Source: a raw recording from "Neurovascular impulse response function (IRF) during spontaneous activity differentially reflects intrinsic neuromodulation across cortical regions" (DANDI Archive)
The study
The authors image the dorsal cortex of awake, head-fixed mice during spontaneous activity and ask whether the coupling between neuronal activity and haemodynamics depends on neuromodulation.

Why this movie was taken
It is one resting-state recording of many, not chosen for what it shows; other files include mutant-sensor controls. Male Thy1-jRGECO1a mouse Thy1_280, no stimulus, cranial windows over both hemispheres, anterior up (picture may be rotated or mirrored). Left: neuronal calcium (jRGECO1a). Middle: norepinephrine (GRAB-NE). Right: total haemoglobin from reflectance (dilating vessels brighten). All panels show the same field as change from each pixel's clip median; brighter is more, and black is outside the exposed cortex. 181 frames, 0 to 54 s, 0.3 s apart; in the middle and right panels every other frame is interpolated. Pupil diameter is 54% of eye diameter in the first 2 s and 34% by 6-8 s (recording median 33); whisking is highest at 20-22, 28-32 and 48-50 s. Single cells are not resolved; fluorescence is haemoglobin-corrected but vessel artefacts can remain; smoothed; motion and bleaching not corrected for this clip; contrast is specific to this movie; scale not recorded.

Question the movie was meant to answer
How do cortical calcium, norepinephrine signal and blood volume vary over time and across the cortex at rest, and how do they relate to one another and to arousal?

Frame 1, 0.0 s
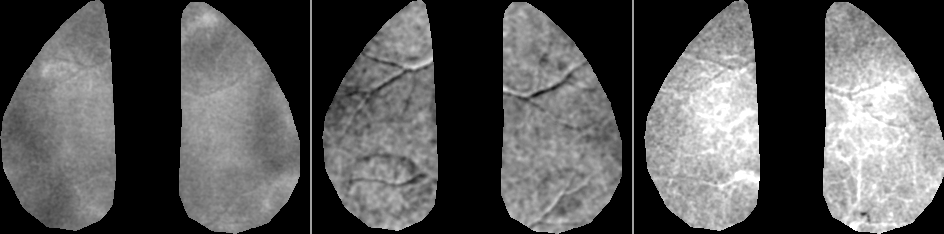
The mouse cortex here is supplying blood to excitatory neurons while locus coeruleus axons bathe the tissue in norepinephrine. Thy1-jRGECO1a reports pooled calcium from pyramidal cells and their processes, GRAB-NE reports extracellular norepinephrine, and total haemoglobin reports blood volume. In other work, active neurons and their neighbours release signals that relax arteriolar smooth muscle, so blood volume rises about a second or more later. Norepinephrine rises with arousal and can constrict vessels, as well as altering neuronal firing. With no stimulus, the recording asks how far blood volume follows neurons and how far it follows arousal.

At the start, blood volume is well above its clip median across the central cortex of both hemispheres, less so at the frontal poles and lateral edges, and branching surface vessels stand out, probably as dilated arterioles. Pyramidal calcium is also above its median over most of the cortex, by 2 to 3% centrally and least laterally, while norepinephrine is middling. The paired dark and bright edges along vessels in the GRAB-NE panel are probably motion or residual haemoglobin, not release. The wide pupil and raised central activity indicate arousal, so the high blood volume may be a response to activity that began before the clip; one frame cannot test that.

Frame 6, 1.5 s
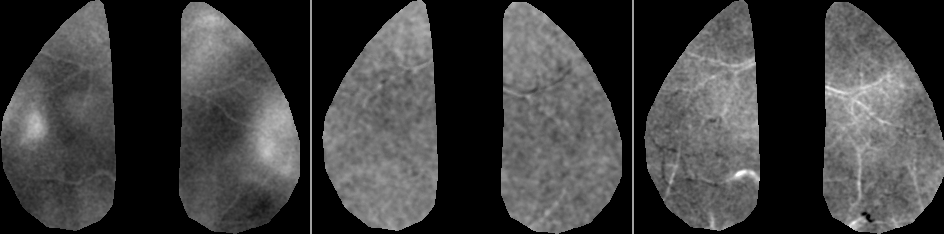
The blood volume surplus is draining away while pyramidal cells shift from broad central activity to strong regional bursts. Total haemoglobin falls steadily over 1.5 s, mostly in the tissue and fine branches between the large surface vessels, which remain above their median. Small vessels are probably returning toward resting tone after an earlier dilation. Norepinephrine dips slightly and returns toward its median, with no surge to suggest that fresh release is driving a constriction.

Central calcium stays raised until about 0.9 s, then falls below its median by 1.5 s along with posterior cortex. Over the same half second calcium rises in lateral cortex, over a wide patch in one hemisphere and a small focus in the other, probably in somatosensory areas. Such near-mirrored bursts could reflect callosal coupling or shared thalamic input, and the new patchiness may mean arousal is waning. Lateral blood volume has not risen with the burst, as expected if vessels lag neurons; the next seconds test that.

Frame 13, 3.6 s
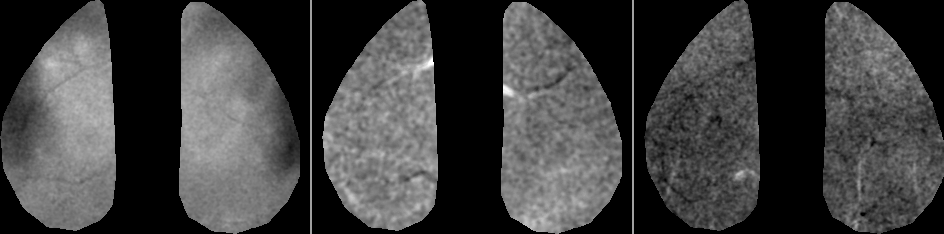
Pyramidal activity now alternates between brief bursts and quiet periods while blood volume finishes its descent and settles around its median. The lateral burst spreads along the lateral and frontal margins of both hemispheres by 1.8 s as a medial patch falls silent, then ends within about 0.3 s. Lateral calcium drops well below its median, most deeply in one hemisphere, and stays there, probably through synaptic inhibition or a network down state. Between 3.3 and 3.6 s calcium jumps across medial and central cortex on both sides while lateral cortex stays low, a speed that suggests shared thalamic or long-range cortical drive.

Total haemoglobin reaches its median by about 1.8 s, posteriorly before frontally, then wavers, and the large frontal vessels lose their surplus by 3.6 s. The lateral and frontal bands that burst at 1.8 s hold slightly more blood than the rest of the cortex at 2.4 to 3.0 s, clearest in the hemisphere with the larger burst, so a small local dilation is possible beneath the wider decline. Tissue norepinephrine shows no clear trend; the reversing signal along vessels is probably artefact. The earlier decline therefore has no visible norepinephrine surge behind it, and may be recovery from an earlier dilation.

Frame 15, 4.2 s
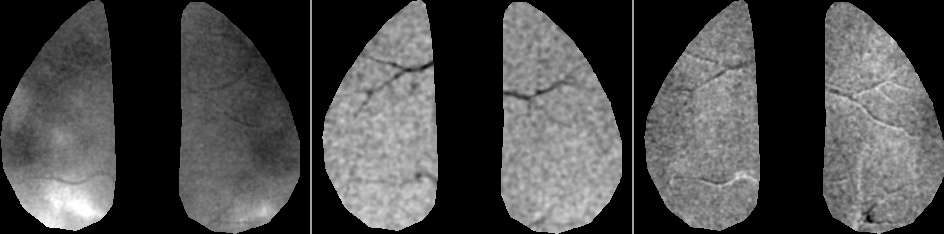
Pyramidal activity moves to the back of the cortex. The medial and central activation fades within 0.3 s, first frontally and more slowly in central cortex, while calcium rises weakly at the posterolateral edges. By 4.2 s a strong burst occupies posterior cortex, probably visual areas, in one hemisphere, with only a weak counterpart in the other so far. Unequal local or thalamic drive could explain this asymmetry, unlike the near-mirrored earlier bursts.

Total haemoglobin jumps by about 1.2 uM across tissue in both hemispheres between 3.6 and 4.2 s, including where calcium is falling. So large and uniform a change within one 0.6 s step is fast for a shared change of arteriolar calibre; breathing, pulse, brain motion or measurement noise is at least as likely, although a delayed response to the medial activation may contribute. The posterior burst is too recent to explain it. Tissue GRAB-NE signal rises with it, over equally little time, and the vessels reverse contrast, so this single step is not evidence of release.

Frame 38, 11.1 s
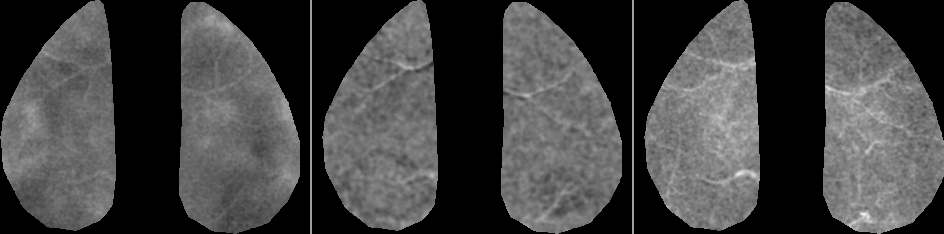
Neurovascular coupling now shows clearly: the posterior burst is followed by a blood volume rise in the same posterior cortex. Total haemoglobin there climbs about 2 uM above the rest of the cortex by 5.4 to 6.0 s, with the local surface vessels standing out, and is nearly back by 7.8 s. This match in place and a lag of about 1 to 2 s suggest local arteriolar dilation. The opposite posterior cortex also fires strongly by 4.5 to 4.8 s, reaching a similar peak at its posterolateral edge but starting later and ending sooner, yet gains only about 0.5 uM. The vascular response is thus far more lopsided than the firing; longer activity in the first hemisphere may matter.

Posterior calcium falls far below its median by 6.6 s, within a wider quiet period and probably a network down state. GRAB-NE signal falls after 4.2 s and averages about 0.6% below its median from 5 to 10 s, which fits the constricting pupil and waning arousal; its extra posterior dip is probably residual haemoglobin absorption. Meanwhile blood volume outside posterior cortex stays modestly raised from 6.6 s. Near-mirrored central calcium activation at 9.6 to 9.9 s precedes a blood volume rise at 10.8 s that is cortex-wide but largest centrally, plausibly a second coupled response.

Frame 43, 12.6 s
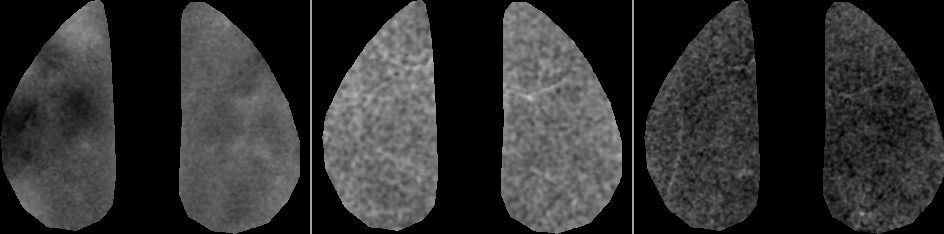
Blood volume now drops across the whole exposed cortex, while pyramidal activity stays regional, so local neuronal coupling alone cannot explain the fall. Much of the fall takes less than about 0.6 s and is over by 11.4 s; a further dip to about 0.9 uM below the median comes at 12.6 s in both hemispheres. Central cortex holds its surplus slightly longer, which fits a coupled response to the 9.9 s activation. So abrupt and uniform a change is fast for adrenergic constriction, so breathing, blood pressure, motion or measurement noise may contribute.

Whisking is modestly raised around 10 to 12 s, and calcium is slightly above its median across most of the cortex until 11.7 s. Pyramidal cells fire most in lateral and frontal cortex at 11.4 to 11.7 s, largely fade by 12.0 s, then burst along the frontolateral margin of one hemisphere at 12.3 s. Lateral and central cortex of the other hemisphere falls deeply silent by 12.6 s, probably a local down state. Any dilation from these bursts may still be pending.

GRAB-NE signal rises broadly at 12.0 s and is back below its median by 12.6 s. That single excursion is no larger than the signal's frequent unexplained jumps, so it shows no sustained release.

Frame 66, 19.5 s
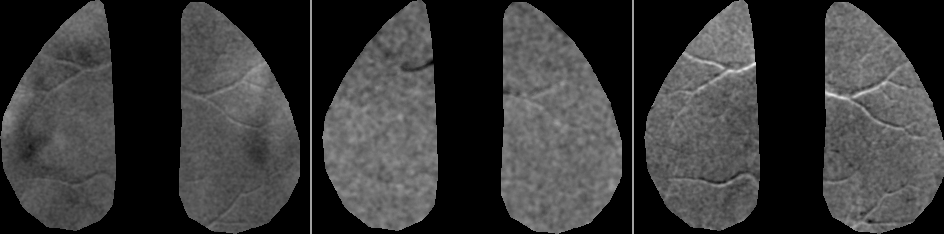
Blood volume climbs only part of the way back and stays a little below its median over much of the cortex, with regional pyramidal bursts lifting it locally. Whole-cortex total haemoglobin is still about 0.4 uM low at 13.2 to 13.8 s, touches its median near 14.4 s and then hovers below it until about 19.2 s. From 14.7 to 15.6 s a strong lateral and frontal calcium burst occupies one hemisphere, with weaker posterolateral patches in the other; by 16.2 s it is gone and that hemisphere's burst region holds about 0.7 uM more blood than the rest, consistent with local dilation 1 to 1.5 s after onset. The same hemisphere fires again at 16.8 and 17.4 s, and its frontolateral cortex keeps a slight surplus. Near 19.5 s frontal blood volume is rising, with large surface vessels standing out.

Lateral silent patches flanked by active strips are mirrored across hemispheres by 19.5 s, probably through callosal or thalamic coupling.

Tissue GRAB-NE signal is subdued for most of this interval, averaging about 0.5% below its median, with one isolated upward jump at 17.4 s that does not last. Low norepinephrine here accompanies low blood volume, so it does not by itself produce dilation. The vessel outlines in the calcium panel are probably residual haemoglobin or motion, not firing.

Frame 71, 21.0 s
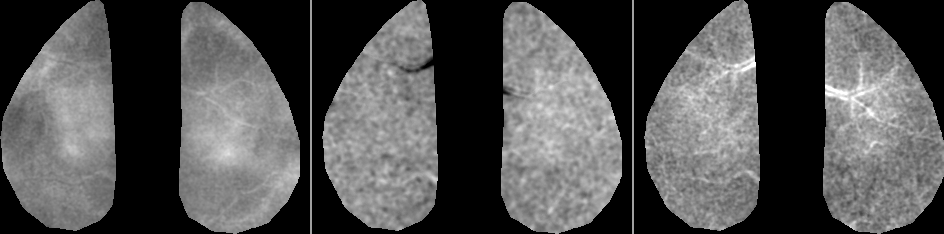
The cortex now enters an aroused, active episode as whisking picks up. Between 19.5 and 19.8 s pyramidal cells switch on across central and medial cortex of both hemispheres, plus a lateral patch in one, probably somatosensory areas receiving movement-related or thalamic drive. Calcium peaks near 20.4 s and eases slightly by 21.0 s, when central foci persist and the pattern becomes more even, although a lateral patch of one hemisphere stays quiet. This activation outlasts most earlier bursts, which fits arousal rather than a brief spontaneous up state.

Blood volume is already high frontally at 19.8 s; total haemoglobin then climbs in central cortex, where tissue and fine branches brighten by 20.4 to 21.0 s, about 1 s after the calcium onset and in matching places. This is probably local arteriolar dilation.

GRAB-NE signal is below its median until about 20.4 s and above it by 21.0 s, in keeping with locus coeruleus release during arousal. One upward step is within the signal's usual fluctuation, and the mutant sensor also brightened after whisking in a control mouse, so release is not yet established. No constriction is visible.

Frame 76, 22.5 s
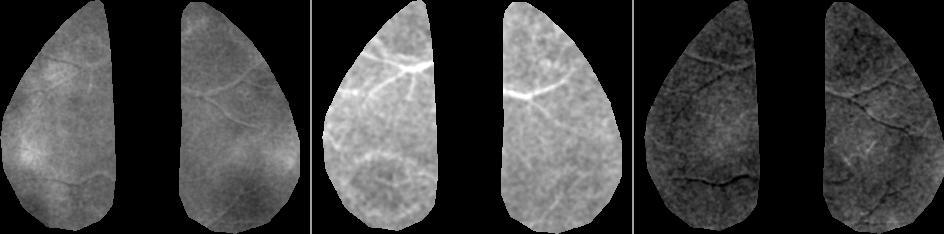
Norepinephrine signal now surges across the cortex as blood volume falls, the clearest opposition between the two so far. Tissue GRAB-NE signal is near its median at 21.6 s, then climbs in both hemispheres through 22.5 s, late in or just after the strong whisking, probably from locus coeruleus release. Total haemoglobin drops well below its median over the same interval, first in frontal and lateral cortex, where the fall is already under way at 21.6 s, before the main norepinephrine climb. Adrenergic constriction could deepen the fall but did not clearly start it; the end of a dilation is another source. Haemoglobin absorption probably explains little of the tissue GRAB-NE rise, because a local blood volume surplus of about 2 uM earlier dimmed it by only about 0.2%, although it may brighten the large vessels.

Central cortex, where pyramidal cells peak again at 21.3 s and then ease toward the level of their surroundings, keeps more blood volume than the rest. Local dilation is probably offsetting a shared decline there. Pyramidal activity then moves to lateral cortex by 22.5 s, strongly in one hemisphere and weakly in the other, whose posterior cortex falls quiet. Lateral blood volume has not yet responded.

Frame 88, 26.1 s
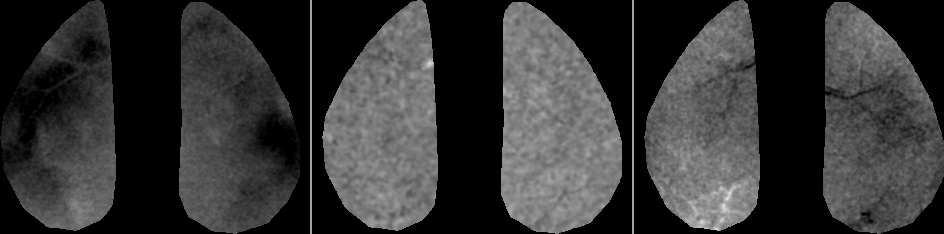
Norepinephrine now ebbs and blood volume recovers only afterwards, which strengthens the case for a delayed adrenergic constriction. Tissue GRAB-NE signal peaks around 22.5 to 23.1 s and falls to a flat, middling level by 24.9 s, probably as locus coeruleus firing drops and transporters clear the transmitter. Total haemoglobin stays low throughout, then rises across both hemispheres by 25.5 s. Because the GRAB-NE decline comes while blood volume is still low, haemoglobin absorption alone does not explain it.

The lateral burst at 22.5 s leaves no clear local blood volume rise over the next 2 s, perhaps because constriction masks it. By contrast, pyramidal cells in posterior cortex of one hemisphere become active at 24.3 s and again at 25.5 s, and blood volume there and in its branching vessels is strongly raised by 25.5 s, much like the earlier one-sided posterior response.

Frontolateral bursts at 24.3 to 24.9 s give way to deep silence, first in one hemisphere's lateral cortex, then in both, probably down states as arousal wanes.

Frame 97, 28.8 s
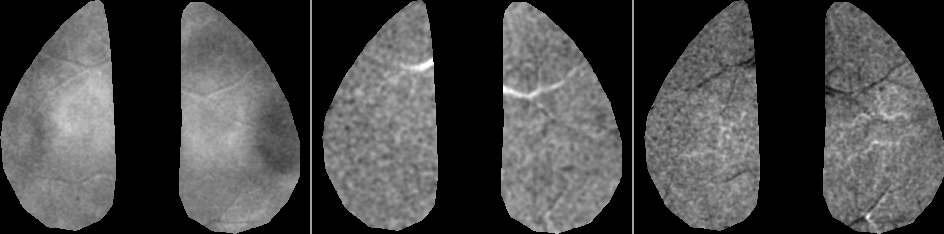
The cortex enters its second aroused episode, and the sequence seen near 20 s repeats: central pyramidal activity first, central blood volume about 1 s later. The lateral silence lifts at 26.4 s and rebounds into a near-mirrored frontolateral burst at 27.0 s, which is over by 27.3 to 27.6 s. Pyramidal cells then switch on across central and medial cortex of both hemispheres at 27.9 s, ease toward their median by 28.5 s and surge again at 28.8 s as whisking picks up, while lateral cortex of one hemisphere remains quiet.

The one-sided posterior blood volume surplus fades by 27.6 s. At 28.2 s total haemoglobin rises in the frontolateral cortex of one hemisphere, about 1 s after the burst there and roughly 0.7 uM above the rest, consistent with local dilation; the other frontolateral cortex, which burst as strongly, shows no such rise. By 28.8 s fine branching vessels stand out in central cortex of both hemispheres, probably dilating arterioles.

Tissue GRAB-NE signal fluctuates around its median without a sustained rise, so this dilation begins without a visible norepinephrine surge. The bright frontal vessels there are probably artefact.

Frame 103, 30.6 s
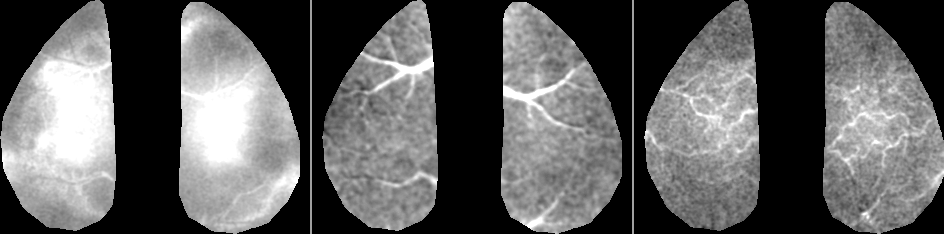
Arterioles in central cortex now dilate fully behind the sustained pyramidal activity, and then the neurons surge again. Total haemoglobin climbs to a peak near 30.0 s, when branching vessels stand out in central cortex of both hemispheres. This extends the roughly 1 s lag and the spatial match described earlier. Calcium meanwhile stays raised centrally, with small separate lateral foci in one hemisphere at 29.4 to 29.7 s, possibly whisker-related columns in barrel cortex, and eases by 30.0 s.

Between 30.3 and 30.6 s pyramidal cells fire far more strongly across central and medial cortex of both hemispheres, and the surrounding cortex except the frontal pole rises too. Renewed whisking could drive this through movement-related or thalamic input. Blood volume is already easing by 30.6 s, mostly outside central cortex, so any response to the surge is still pending.

Tissue GRAB-NE signal dips at 29.4 s, rises at 30.0 s and falls back, too briefly to establish release. The bright vessels there and in the calcium panel are probably artefact.

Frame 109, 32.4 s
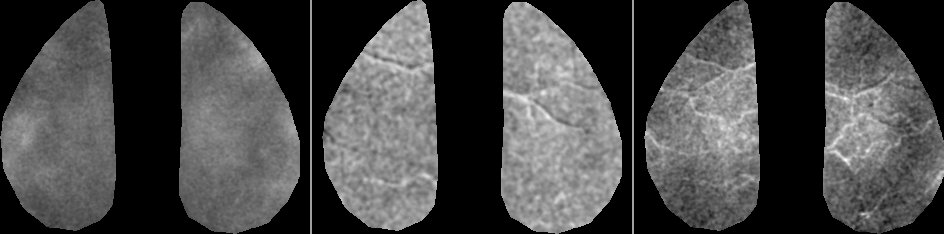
The second aroused episode ends much like the first, with norepinephrine signal rising as pyramidal activity subsides and blood volume retreats to central cortex. The strong activation holds through 31.5 s, with a slight central dip at 31.2 s, then halves within 0.3 s and sinks to a low, nearly even level by 32.4 s. Only a small lateral patch in one hemisphere, possibly whisker cortex, and faint lateral activity in the other outlast it. Fading movement-related drive probably contributes as whisking ends.

Tissue GRAB-NE signal stays above its median throughout, highest around 31.2 to 31.8 s, consistent with locus coeruleus release. It is raised even over central cortex, where blood volume remains high, so reduced haemoglobin absorption does not readily explain it there; absorption may explain the frontal vessels darkening as they fill.

Total haemoglobin holds centrally, probably because the surges keep driving dilation, but falls in frontal and much of lateral and posterior cortex. Local dilation is probably resisting a wider influence, plausibly adrenergic constriction, although the frontal fall is complete by about 31.2 s, too early to show that norepinephrine caused it.

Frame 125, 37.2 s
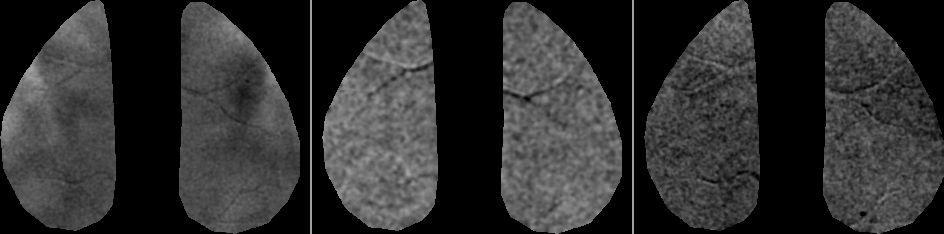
Arousal's vascular aftermath now takes over: once pyramidal drive stops, central cortex loses the blood volume it had been holding while norepinephrine signal stays high. Central total haemoglobin shrinks to a remnant by 33.6 s, mainly in one hemisphere, and is low throughout by 34.2 s, which supports local dilation having offset a wider decline. From about 33.6 to 36.6 s GRAB-NE signal remains 0.4 to 1.1% above its median across tissue while blood volume is mostly below its own, the longest opposition so far and what slow adrenergic constriction would produce, though their correlation cannot show it. The sharp GRAB-NE dip at 37.2 s is a single brief reading, no larger than many other jumps, and does not show norepinephrine being cleared.

Pyramidal cells meanwhile return to patchy activity, with frontolateral silence in both hemispheres by 33.6 s, probably down states. Central and medial cortex of both hemispheres reactivates at 34.5 s, when whisking is slightly raised, and fades by 35.1 s. Only a faint central blood volume surplus follows, perhaps because the activation is brief or constriction masks it. The brief whole-cortex haemoglobin rise at 34.8 s coincides with sharp vessel edges, so motion may contribute. A lateral burst is appearing in one hemisphere by 37.2 s.

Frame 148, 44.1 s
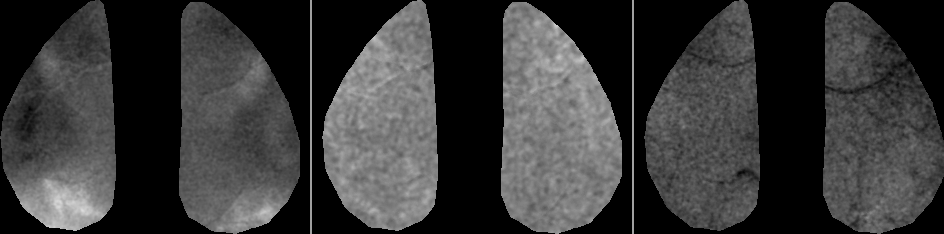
Norepinephrine signal drifts down from its raised level, and blood volume then falls too, so the opposition seen after whisking does not hold here. Tissue GRAB-NE signal is raised again at 37.8 s, wavers near or above its median to 39.6 s, shows only brief rises at 41.4 and 42.6 s, and is well below its median at 43.2 to 43.8 s. Total haemoglobin stays near its median to 39.6 s, rises across the whole cortex at 40.2 s, plunges everywhere for one reading at 42.0 s, and is low again from 43.2 s. Low blood volume with low norepinephrine signal points to another influence, perhaps weak pyramidal activity, breathing or blood pressure.

Frontolateral cortex falls silent at 37.8 s and rebounds into a bilateral burst at 38.1 s; blood volume is then raised locally in the frontolateral cortex of one hemisphere by about 39.0 s, probably local coupling. Activity passes to one lateral focus at 39.3 s and to broad medial and posterior cortex at 39.6 s, but the rise 0.6 s later is too global to assign to it. A lateral burst at 40.8 s, stronger in one hemisphere, leaves at most a faint local rise. By 44.1 s both posterior cortices burst, one more strongly, beside lateral silence; any vascular response is pending.

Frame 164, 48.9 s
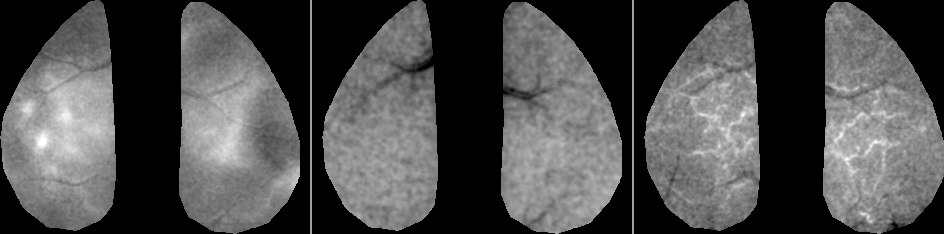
Blood volume again follows pyramidal activity to the right place, first posteriorly, then centrally as the third whisking episode begins. The posterior bursts largely fade by 45.0 s. By 45.6 s total haemoglobin and fine vessels rise strongly in the posterior cortex that fired harder, more than 1 uM above the rest, and only faintly in the other, then subside by 47.4 s. This answers the pending response and repeats the one-sided coupling seen earlier.

Tissue GRAB-NE signal swings above and below its median from one moment to the next between 44.4 and 48.6 s, with no sustained change. Neither the low value at 45.0 s nor the high one at 48.0 s lasts, so this recovery of blood volume cannot be tied to norepinephrine.

After a quiet spell, pyramidal cells switch on across central and medial cortex of both hemispheres between 47.4 and 48.0 s, ease at 48.6 s and surge again by 48.9 s. Discrete foci then stand out in one hemisphere, possibly whisker columns, while the other's lateral cortex stays quiet. Central branching vessels fill bilaterally by then, probably through local arteriolar dilation.

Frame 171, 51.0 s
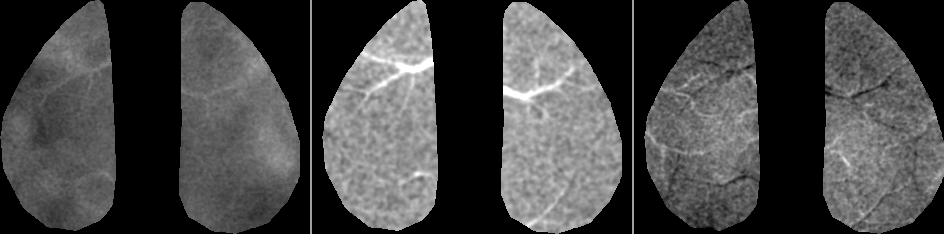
The third whisking episode ends differently in detail from the first two: pyramidal activity first evens out, central vessels are still full, and norepinephrine signal rises as blood volume retreats. Calcium peaks at 49.2 s in central cortex of both hemispheres, with the possible whisker columns standing out strongly, and is nearly even by 49.8 s. It nevertheless stays 1 to 2% above its median across most of the cortex until about 50.7 s and drops only at 51.0 s. The strongest lateral focus is again below central cortex by 49.5 s, as it was when the episode began, so it was a brief event in an otherwise quiet lateral patch. The other hemisphere's quiet lateral cortex recovers and is weakly active by 51.0 s.

Central total haemoglobin and its branching vessels peak around 49.2 to 49.8 s, over 1 s after activity began and about 0.5 s after its peak, then fade by 51.0 s, mostly as central drive eases.

Tissue GRAB-NE signal is near its median at 49.8 s, then rises broadly at 50.4 s and further by 51.0 s, while pyramidal calcium is only beginning to fall. Central blood volume is still high at 50.4 s, which argues against reduced absorption there. Frontal blood volume is already falling by then, so adrenergic constriction is plausible but its order is unresolved.

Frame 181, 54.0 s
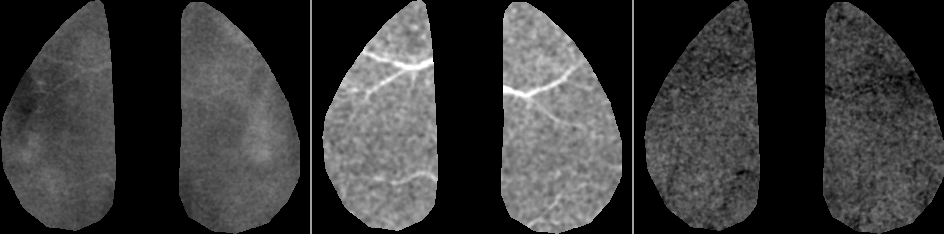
Norepinephrine signal peaks and ebbs quickly after the third whisking episode, and blood volume rebounds with less delay than after the first two. Tissue GRAB-NE signal is highest at 51.6 s, about 1.5% above its median, still raised at 52.2 s and low by 52.8 s, when total haemoglobin is already recovering. Brief release and constriction fit. Haemoglobin absorption is an unlikely cause of a tissue change this large, given how little the signal dimmed under stronger local blood surpluses, but other arousal-linked fluorescence changes remain possible. The posterior ring in GRAB-NE has appeared in the same place before and is probably artefact.

Pyramidal cells burst laterally in both hemispheres at 51.6 s, then within 0.3 s activity shifts to medial and central cortex as lateral cortex goes quiet. It contracts to central foci by 52.5 s and ends by about 53.1 s, leaving small lateral patches. Blood volume is raised by 52.8 to 53.4 s, most in central cortex, a plausible coupled response.

At 54.0 s blood volume drops everywhere by about 1 uM within 0.6 s while norepinephrine signal barely changes. Similar abrupt swings occurred throughout, and the clip ends before showing whether this one lasts. Local pyramidal activity thus explains the placed rises best; norepinephrine may contribute to slower declines, and fast cortex-wide swings need another cause.

